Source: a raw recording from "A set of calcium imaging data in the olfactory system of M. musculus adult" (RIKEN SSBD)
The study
In vivo two-photon GCaMP imaging of sensory neuron cell bodies, their axon terminals in glomeruli, and mitral/tufted cells, comparing nasal airflow conditions and odors at several dilutions.

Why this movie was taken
It is one recording of a series testing benzaldehyde 1:1000 under continuous or periodic airflow; the caption assigns this file to continuous airflow (inferred from a label). It films the olfactory bulb of a living mouse, probably mitral/tufted dendrites in glomeruli (inferred); no structure is labelled. The GCaMP variant is not recorded. Both panels show the same 509 x 24 µm strip, 0.66 µm per pixel, enlarged 3x. Top: fluorescence in gray, fixed contrast, lightly smoothed. Bottom: dF/F against the 41-46 s mean, blurred by 4 µm; black no change, red +30%, yellow +80%, white +150% or more, blue -25%, cyan -50%. The 188 frames, 0.106 s apart, each average 3 scans and cover 41.0-60.8 s of a 315 s recording. Odor onset, the first of six, is inferred at about 48 s; no stimulus or breathing trace exists, and the odor may be pulsed. There is no motion or bleaching correction, so movement can mimic signal.

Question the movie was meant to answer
Does fluorescence change around odor presentation under continuous airflow, and if so where, when and with what time course?

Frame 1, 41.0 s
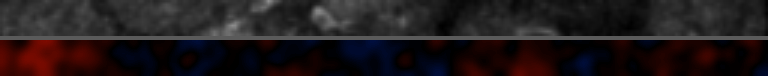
The olfactory bulb is at rest here, several seconds before the inferred odor onset. Sensory neurons that share one odorant receptor send their axons to the same glomeruli, where they release glutamate onto the apical tufts of mitral and tufted cells. Depolarization then lets calcium in through NMDA receptors and voltage-gated channels, and GCaMP reports it. Local interneurons restrain both the axon terminals and the tufts, so a glomerulus can be excited or suppressed.

Breathing normally delivers odor in pulses, and in other work sensory neurons also carry mechanical, airflow-driven signals to the bulb (reviewed in PMC12506969). Continuous flow should weaken that rhythm, so the test is whether benzaldehyde then evokes a sustained, adapting or patterned response, and in which glomeruli.

The strip could cross several glomeruli: broad, diffusely fluorescent areas, probably dendritic neuropil, are separated by darker gaps that may be glomerular borders or vessels. A few compact or curved brighter profiles are perhaps cell bodies or thick dendrites. Calcium is close to baseline, with patchy deviations of both signs; the strongest is a rise of roughly 10-15% in the neuropil at one end. That could be spontaneous or airflow-driven activity, but noise or slight tissue movement would look similar in a single frame.

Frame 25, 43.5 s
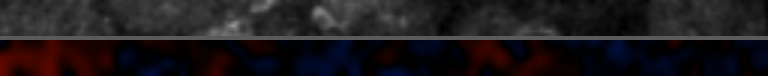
The bulb is still in its pre-odor state, but calcium in the neuropil fluctuates weakly rather than staying flat. The end domain falls from its early rise to slightly below baseline by about 42 s, passes near baseline, and is raised again by about 7% at 43.5 s. The domain beyond the dark gap is raised by up to 8% around 42 s, when the end domain is low, and a middle stretch rises by about 6% only briefly near 42.7 s.

Each swing spans tens of micrometres and roughly respects the darker borders, as expected if tufts within a glomerulus share input and local inhibition. Spontaneous or airflow-driven drive, differing between glomeruli, is therefore plausible, although many swings last only one or two frames and some may be noise. The bright cell-like profiles hold position, arguing against sideways movement, though slight focus shifts remain possible. No domain holds a sustained change, so fluctuation of about 5-10% is the background an odor response must exceed.

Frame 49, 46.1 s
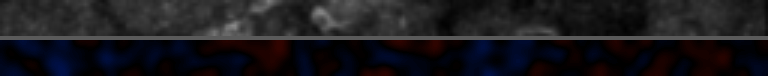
The bulb remains in its pre-odor state, and its neuropil keeps fluctuating without settling into a response. The clearest swing is a shallow dip that is not confined to one glomerulus. The middle domain, between the curved cell-like profile and the dark gap, is about 5% low at 44.6-44.8 s, touches baseline at about 45.0 s, is about 5% low again at 45.2-45.3 s and is back by 46.1 s. Around 45.0 s its inner flank and the adjoining territory are also about 5% low, and the neuropil across the gap falls furthest, by about 9%, before rebounding within 0.2 s.

A brief loss of spontaneous or airflow-driven input, or local inhibition of the tufts, could lower calcium this way. However, the dip touches several territories and the bright strand beside the middle domain dims with it. The profiles do not move sideways, so a small focus shift, or noise, is at least as likely. The end domain's rise has gone by 44.0 s and it finishes slightly low. Nothing yet looks like odor-evoked activity.

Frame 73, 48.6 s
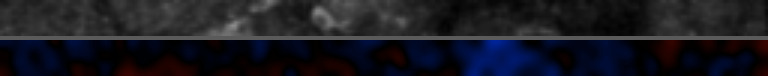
The bulb crosses the inferred odor onset, at about 48 s, with no glomerular excitation visible by 48.6 s: no domain shows a lasting calcium rise. The clearest changes are two brief drops in the neuropil just beyond the dark gap. Its signal is about 5% low through much of 46.5-47.4 s, recovers, falls by about 9% at 47.9-48.0 s, returns slightly above baseline by 48.2 s, then falls by about 8% at 48.6 s.

The last dip could be the start of odor-evoked inhibition, with interneurons driven by neighbouring glomeruli reducing transmitter release or hyperpolarizing the tufts. However, an equal dip came at about the inferred onset and weaker ones preceded it, so this is within the domain's own fluctuation. This neuropil is also dim, which makes its fractional signal noisy, and a small focus shift cannot be excluded. A drop that persists or recurs with the odor would favour inhibition.

The end domain still swings low, high and low again, by about 5-8% over roughly 2 s. No domain has shown a regular rhythm at a sniffing pace so far, as expected if continuous flow removes the periodic airflow drive.

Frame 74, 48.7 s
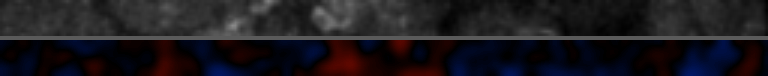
The drop in the neuropil beyond the dark gap does not hold: its signal is back near baseline, only faintly low, about 0.1 s after its minimum. Interneuron-driven inhibition from a continuing odor would more likely keep the tufts' calcium low for longer, and GCaMP would smooth a brief change. So fast recovery weakens the inhibition reading offered at 48.6 s and makes a small tissue shift or noise in this dim area more likely.

Meanwhile the middle domain, around and beside the bright curved profile, rises by about 4% overall and 10-12% in patches, up to the edge of the gap. With odor onset inferred at about 48 s, this could be the first excitation of tufts by benzaldehyde-activated sensory axons. However, it is no larger than the pre-odor swings, and the curved profile blurs and changes outline in the same frame, as a focus shift would also produce. Only persistence or growth over the next frames would make it a response.

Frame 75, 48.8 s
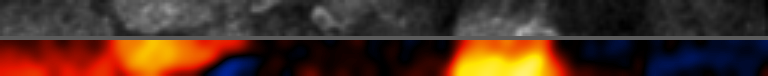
At least two glomerular territories are suddenly excited, and this is the first change well beyond the pre-odor swings. Within about 0.1 s, the neuropil beyond the dark gap climbs from slightly below baseline to about +70%, reaching +95-110% at its brightest. The territory on the far side of the middle domain rises in two steps of strength, about 55% next to the middle domain and 20% at the end, which may be separate glomeruli. The middle domain returns to near baseline, so its rise at 48.7 s was not the start of a response.

Benzaldehyde probably made sensory axons fire nearly together, releasing enough glutamate to depolarize the tufts at once. Receptor-specific input would explain the sharp borders and the unresponsive glomeruli between and beyond. A shift alone is unlikely to brighten whole domains this much; only the small low patch beside the bright strand could be movement. All three territories rise within one frame, so their order of onset is not resolved, and the lag of about 0.8 s is uncertain because onset is inferred.

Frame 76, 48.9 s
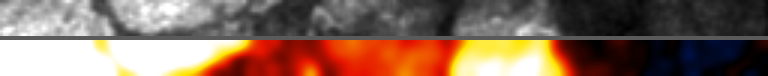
Excitation is growing steeply and spreading to more glomeruli. The two adjoining territories on the far side of the middle domain jump from about +30-70% to at least +150%, overtaking the neuropil beyond the dark gap, which led at 48.8 s and now reaches roughly +100-150%. A dark seam stands out between the two brightened territories, supporting separate glomeruli.

The middle domain climbs from baseline to about +30-50% within 0.1 s, so my description of it as unresponsive was premature. It may receive weaker or later receptor input, although light from active tissue above or below could contribute.

Continued sensory release, probably reinforced by external tufted cells and glutamate spillover among tufts, would drive calcium up this fast. The far end stays near or slightly below baseline, which argues against a global brightness change. The different onsets and slopes suggest glomerulus-specific recruitment, but a single-frame delay cannot establish receptor sensitivity.

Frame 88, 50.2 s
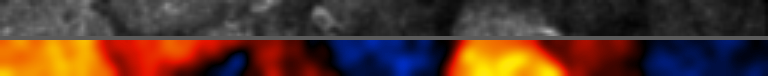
The glomeruli respond in repeated bursts rather than one lasting rise. Calcium is high in most territories at 49.1-49.2 s, falls by about 49.5 s, peaks again at 49.7-49.8 s and falls by 50.2 s, roughly 0.6 s per cycle. No such rhythm preceded the odor, so steady airflow modulation alone is an unlikely source. Odor pulsing, a breathing effect on odor delivery, or external tufted cell bursting could each time the release. The glomerulus inside the seam is already climbing again at 49.6 s while the end territory is still falling, so they do not share one clock exactly.

The middle domain is strongly recruited, to about +100% in each burst. It returns only to baseline after the first and sinks about 10% below after the second, so suppression appears after repeated excitation. A newly recruited territory bordering the early-leading one reaches about +130% or more twice, falling to about +20% and then +10%.

The early-leading neuropil instead declines from about +125% to +65%, with only a small second hump. Its neighbours' rapid falls suggest slow GCaMP is not the whole cause. Sustained receptor input with adaptation is more likely. The far end rises by about 30% and then 15%, perhaps partly from scattered light.

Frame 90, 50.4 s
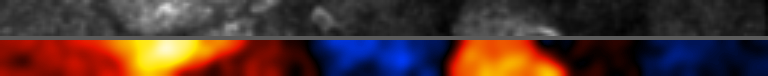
One glomerulus starts a new burst while its neighbours are still relaxing, so the shared rhythm does not time all glomeruli identically. The territory just inside the dark seam brightens slightly at 50.3 s, then its core jumps from roughly +50% to about +115% by 50.4 s, some 0.6 s after the last peak. Across the seam, the end territory falls from about +60% to +20%, which supports their being separate glomeruli. A higher-affinity receptor or stronger input could bring these tufts to threshold earlier in each cycle of drive, though the neuropil beyond the gap was strongest at the first onset, so the order is not fixed.

That neuropil eases only to about +50%, and its neighbour returns to near baseline. The end territory's fast fall again makes slow GCaMP an unlikely sole cause of this persistence. The middle domain is about 14% low while the curved profile remains in place. It sank before the neighbouring glomerulus began this burst, so its calcium drop cannot be a consequence of it; lost drive after its own bursts or inhibition left from the shared bursts are both possible. The far end is also slightly low.

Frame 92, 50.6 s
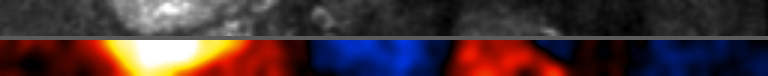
The latest burst is staying confined to one glomerulus. Inside the seam, calcium in the core of the tufts climbs from about +115% at 50.4 s to at least +150% at 50.5 s and holds there through 50.6 s, with the rise slowing across the territory. The end territory instead keeps relaxing to only about +7%, although it had joined the earlier bursts. A pulse of odor or air shared by all glomeruli would have to be too weak now to recruit the neighbours, perhaps because their inputs have adapted or their receptors bind benzaldehyde less well. Local bursting of external tufted cells, synchronized within this glomerulus, is another explanation.

The neuropil beyond the gap drops from about +50% to +20% in 0.2 s, so its drive is probably fading, and the sustained input I inferred earlier was only transient. The middle domain stays about 14% low without deepening as this glomerulus brightens. That gives no sign of added lateral inhibition. In other work, suppressed mitral/tufted calcium usually went with reduced glutamate input (PMC8059884), so loss of excitatory drive is at least as likely as direct inhibition.

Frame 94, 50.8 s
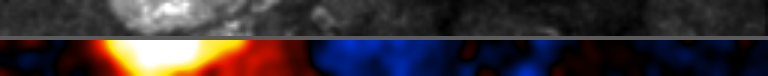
Strong excitation is now confined to one glomerulus, while the neuropil beyond the dark gap, the first to lead the response, has switched off. Calcium in its tufts falls from about +20% to +8% and then to about 4% below baseline within 0.2 s. GCaMP decay toward the old baseline would normally slow on approach. The steady fall therefore suggests that calcium is heading for a lower floor, through added inhibition or loss of tonic excitatory drive, though the slight undershoot is still within noise for such dim tissue.

The glomerulus inside the seam keeps the core of its tufts at or above +150%, so glutamate drive or recurrent external tufted excitation still offsets calcium clearance. Tissue on its inner flank stays about 20% up, perhaps from its own dendrites or scattered light. The end territory reaches baseline, and the middle domain remains about 12% low with its curved profile in place, so the suppression there is real enough to persist but its cause is open.

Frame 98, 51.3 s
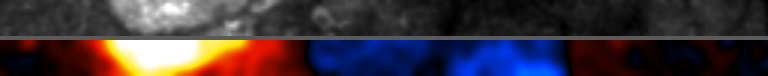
The neuropil beyond the dark gap is now being suppressed: its calcium sinks steadily from near baseline to about 20% below, and somewhat lower at one edge, over roughly 0.5 s. The undershoot I called within noise at 50.8 s was therefore the start of a real decline. These tufts led the excitation, so they have switched from strong drive to below their resting state. Periglomerular or short-axon cells may be holding down transmitter release or the tufts themselves, or adapted sensory axons may have stopped their resting release; suppressed mitral/tufted calcium usually accompanied reduced glutamate in other work (PMC8059884). The drop ends sharply at a border with slightly raised neighbouring tissue, which fits a glomerulus-specific effect. The curved profile within this dim domain fades too, but profiles nearby hold their place, so movement is a less likely cause.

The glomerulus inside the seam keeps its core at or above +150% without the fall seen roughly 0.6 s into earlier cycles, so its bursts have given way to a plateau, probably from sustained receptor input or recurrent excitation. The middle domain remains about 10% low, its ring-like profile still in place.

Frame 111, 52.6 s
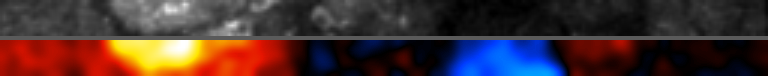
The plateau in the glomerulus inside the seam is giving way. Calcium in the core of its tufts holds at or above about +150% until roughly 52.2 s, though the territory as a whole eases from 52.0 s. By 52.6 s the core is near +130% and the whole averages about +90%. Receptor adaptation, transmitter depletion or the end of the odor could each reduce its drive; the pulse length is unknown.

As it weakens, its neighbours recover. The end territory rises from near baseline to about +20%, with a brief dip at 52.3-52.4 s, and the middle domain returns from about 10% low to near baseline by 52.6 s, its ring-like profile still in place. This timing fits release from lateral inhibition driven by the active glomerulus. But the middle domain was already low before that glomerulus fired alone, so slow recovery from its own earlier bursts fits as well, and weak renewed input could lift the end territory.

The neuropil beyond the gap stays suppressed and deepens to about 28% below baseline, with an edge near -35 to -40%, so its suppression probably has a different source or outlasts its trigger. A lasting focus shift would have to spare the neighbouring tissue, which makes it less likely.

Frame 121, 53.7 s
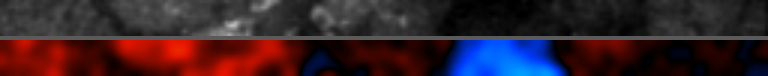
The last strongly excited glomerulus is switching off. Calcium in the core of its tufts declines slowly to about +110% at 53.0 s, falls faster to about +50-60% by 53.4 s, and reaches about +25-30% by 53.7 s, the core fading with its surround. The absence of a new burst suggests that effective glutamate drive has collapsed, whether from odor offset, adaptation or transmitter depletion, leaving calcium clearance and GCaMP unbinding to set much of the decay.

The inner flank stays near +20-24% for most of this fall, so scattered light alone, which I suggested earlier, cannot explain its signal. The end territory wavers between about +10% and +25% rather than rising further, which weakens the case for simple release from inhibition.

The neuropil beyond the gap remains about 28-29% low with no recovery. Its suppression therefore does not track this glomerulus's activity; slow inhibition, an unseen source, lost tonic input or an after-hyperpolarization could sustain it, and a persistent focus shift remains possible but would have to be confined to this domain. The middle domain stays near baseline.

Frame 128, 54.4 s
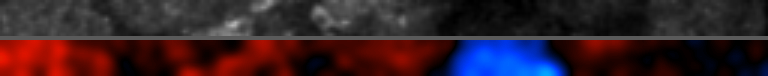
The glomerulus that fired longest has now finished its response. Calcium in its tufts falls from about +20-28% to within roughly 5-10% of baseline by 54.4 s, slowing at the end as expected when calcium clearance and GCaMP unbinding follow lost drive. It has not undershot so far, unlike the neuropil beyond the dark gap.

The end territory across the seam instead rises slightly, from about +15% to +20-22%, mostly from 54.2 s. With its neighbour nearly silent, scattered light cannot explain this, so these tufts probably have weak input of their own, or are rebounding as inhibition fades. The inner flank also keeps some signal, near +12-15%. The middle domain is near baseline at 53.9 s and then reaches about +10%, slightly above its pre-odor range.

The neuropil beyond the gap eases only from about 29% to 25% below baseline, so its suppression has outlasted all visible strong excitation. That fits slow inhibition or lost tonic input. Bleaching is unlikely, because neighbouring tissue under the same light has not fallen; a focus shift confined to this domain is harder to exclude.

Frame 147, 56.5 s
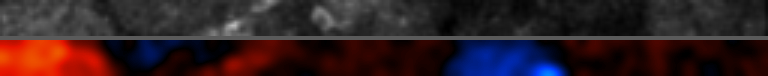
The neuropil beyond the dark gap is starting to recover from suppression. Its calcium eases from about 25% below baseline at 54.4 s to about 19% below by 56.1 s, then to about 13% below at 56.5 s, although one edge stays near -25 to -30%. Slow inhibition wearing off, or sensory axons regaining tonic release after adaptation, would fit a return over seconds; these data cannot separate them. The neighbouring profiles have not shifted, so drifting focus is a weaker explanation.

The glomerulus inside the seam settles at baseline or 1-3% below from about 55.7 s, so any undershoot is far smaller than in that neuropil despite firing longer.

Across the seam, the end territory stays active: it rises to about +28% at 55.1 s, dips and returns to about +28% at 55.8-55.9 s, falls to about +15% at 56.2 s and climbs to roughly +34% at 56.5 s. Its tufts probably receive weak, fluctuating input of their own, from lingering odor, airflow or spontaneous bursting. No other glomerulus joins it strongly.

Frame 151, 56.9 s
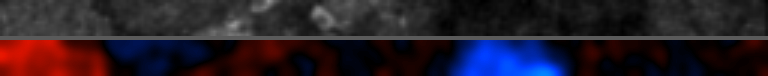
The neuropil beyond the dark gap slips back into suppression. Its calcium falls from about 13% below baseline to about 20% below within 0.4 s, and its lowest edge stays near -30%. The recovery I described at 56.5 s was therefore partly a brief upswing. These tufts probably still have reduced tonic input or ongoing inhibition, with a fluctuating drive on top.

The end territory fades over the same interval, from about +34% to +20%, mostly by 56.7 s, so its latest rise was another weak, transient burst. Both territories had risen together just before, so a shared airflow or breathing fluctuation could drive them, but one paired swing cannot show this. The bright strand and middle domain also ease slightly toward baseline, so a small focus change may contribute, although the ring-like profile stays sharp and in place. The glomerulus inside the seam remains only about 3% low, and no new glomerulus is recruited.

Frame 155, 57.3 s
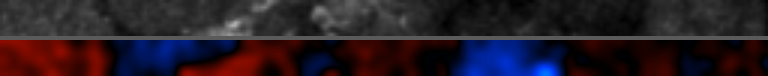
The end territory's weak burst is dying away, while the suppressed neuropil beyond the dark gap lifts slightly. The end tufts hold near +20% until 57.0 s, drop to about +12% by 57.1 s and then level off. Input that ended abruptly, followed by calcium clearance, would give such a step, but they remain above their pre-odor level, so some weak drive probably persists.

The neuropil beyond the gap moves the other way, from about 21% below baseline to about 14% below by 57.1 s, then stays there, with its lowest edge still near -25%. These opposite changes weaken the shared airflow or breathing fluctuation I suggested at 56.9 s, and separate local inputs are more likely.

The glomerulus inside the seam slips to about 3-6% low, and 10% low at its core. Tissue along the bright strand edges up to about +10%, but the strand also brightens and changes outline, so a focus shift could explain this. No new strong response appears.

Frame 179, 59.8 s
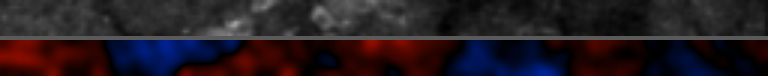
The bulb has settled into its post-response state, with only weak activity in the end territory. Calcium there climbs to about +26% by 58.1 s, falls almost to baseline, about +5%, at 58.6 s, returns to about +16% at 59.0 s, dips, reaches about +20% near 59.6 s and eases to roughly +10%. The tufts across this territory change together while its neighbour inside the seam stays about 5% low, so common glomerular input or external tufted cell bursting is likelier than a strip-wide brightness change. The near-complete fall at 58.6 s shows that any drive fluctuates strongly. Yet the territory averages above its pre-odor level, and its peaks exceed the swings of 10% or less seen before odor, so lasting odor or a lasting change in excitability remains possible.

The neuropil beyond the dark gap eases from about 14% low to 7-8% low by 59.3 s, dips to about 12% low, then lifts to about 6% low, its deepest edge recovering to about -10%. Suppression may be fading as inhibition wanes or tonic input returns; one upswing here has already reversed, so the trend is slow and uneven.

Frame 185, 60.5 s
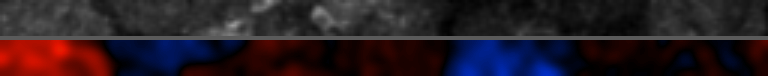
The end territory is producing another weak burst while the rest of the strip stays quiet. Calcium in its tufts reaches about +16% at 60.0 s, drops to roughly +7% by 60.2 s, then climbs over three successive frames to about +21% at 60.5 s. The rise fills the territory and stops at the seam, beyond which the neighbouring glomerulus remains about 5% low, so common glomerular drive is likelier than a strip-wide change. The two peaks lie about 0.5 s apart, near the earlier odor-burst cycle. Residual airflow or external tufted bursting could set that pace, but the first peak is one frame long and may be noise or movement, and earlier swings here were irregular.

The neuropil beyond the dark gap slips from about 5% to 11% below baseline, so the lift at 59.8 s was again temporary. Its tufts have not fully regained their pre-odor level some 12 s after the inferred onset, probably through reduced tonic input or slow inhibition. The middle domain stays near baseline.

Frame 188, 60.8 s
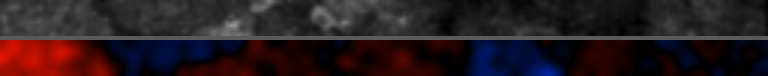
The end territory keeps its weak activity, and the bulb has no new strong response as the clip ends. Its tufts hold near +20-25% for 0.3 s, with a slight maximum at 60.7 s rather than a peak at 60.5 s. The spacing from the previous peak is therefore nearer 0.7 s, which weakens the match to the odor-burst cycle that I suggested. Weak local input or external tufted cell activity remains plausible, and the neighbour across the seam stays near or slightly below baseline.

The neuropil beyond the dark gap lifts from about 11% to 4% below baseline in one frame, then stays at about 5-6% low. Such a small, abrupt change in dim tissue may be noise or focus, so it does not establish that suppression has ended, though most of its earlier deficit is gone.

Overall, strong excitation began at about 48.8 s and differed between glomeruli in bursts, plateau and later suppression. Without breathing or stimulus traces, this clip cannot assign those patterns to odor pulsing, airflow or bulb circuitry.

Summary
Sensory axons sharing one receptor converge on glomeruli and excite mitral/tufted dendrites, while interneurons restrain both. GCaMP reports the resulting calcium, here probably in dendritic tufts. Before 48.8 s the neuropil only fluctuated weakly, by 10% or less. At 48.8 s, three territories were excited within one frame: the neuropil beyond the dark gap was strongest at about +70%, and the territories on either side of the seam overtook it by 48.9 s.

Several territories then burst twice, about 0.6 s apart, until 50.2 s. The middle domain reached about +100% each time, while the early-leading neuropil declined with only a small second hump. From 50.4 s the glomerulus inside the seam fired alone, held a plateau until about 52.0 s and was near baseline by 54.4 s. The middle domain was 10-14% low from 50.2 s, before that solo firing began, and recovered by 52.6 s. The early-leading neuropil sank about 28% below baseline by 52.6 s and recovered slowly to about 5% below by the end. The end territory stayed about 15% raised, with irregular swings, to 60.8 s. Adaptation, lost tonic input, lateral inhibition and external tufted cell bursting could shape these patterns, but none was measured.

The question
The movie answers it largely. Fluorescence clearly changes near the inferred odor onset: pre-odor frames (41.0-48.7 s) show only weak swings, whereas 48.8-48.9 s show steep, bordered rises, strongest inside the seam, in the end territory and beyond the gap. The time course differs by place: paired bursts (49.1-49.8 s), a single-glomerulus plateau (50.5-52.0 s), its decay by 54.4 s and suppression beyond the gap (from 50.9 s). The far end responds least, about +30% and then +15%.

The periodic-airflow recording of the same field shows what continuous flow removes. There most territories oscillate every 0.6 s before odor, by up to about 30% either way in the middle domain; here that rhythm is absent. The odor response nevertheless begins with similar territories and similar timing, including two early bursts, the long plateau and the suppression beyond the gap. This is one trial of each, so differences in size cannot be judged. Attribution to benzaldehyde and true latency remain uncertain because onset is inferred and no stimulus or breathing trace exists.

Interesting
1. The neuropil beyond the gap switches from strong early excitation to suppression lasting about 10 s. I am fairly confident the decrease is real: it respects borders, neighbouring profiles do not move, and it recurs in the periodic trial. Its cause is open. In other work, suppressed mitral/tufted calcium usually accompanied reduced glutamate (PMC8059884), so lost tonic release is as plausible as slow inhibition. Image glutamate and calcium together across the six presentations, then block GABA-B receptors locally.

2. Two bursts about 0.6 s apart appear although no such rhythm precedes the odor, then give way to a plateau in one glomerulus while its neighbours fall silent. Its drive may outlast theirs through receptor affinity or recurrent external tufted excitation. I am confident of the divergence, but not of the mechanism or of a true rhythm over so few cycles. Record breathing and odor concentration, and image axon terminals and tufts together across dilutions.

3. The middle domain falls below baseline after its own second burst, before its neighbour fires alone, and recovers as that neighbour wanes. Lateral inhibition may contribute, but the early onset favours lost drive or inhibition recruited by the shared bursts, and strong lateral inhibition was scarce in other work (PMC6367436). My confidence in any one cause is low. Optogenetically activate the neighbour alone, with and without silencing short-axon or periglomerular cells.

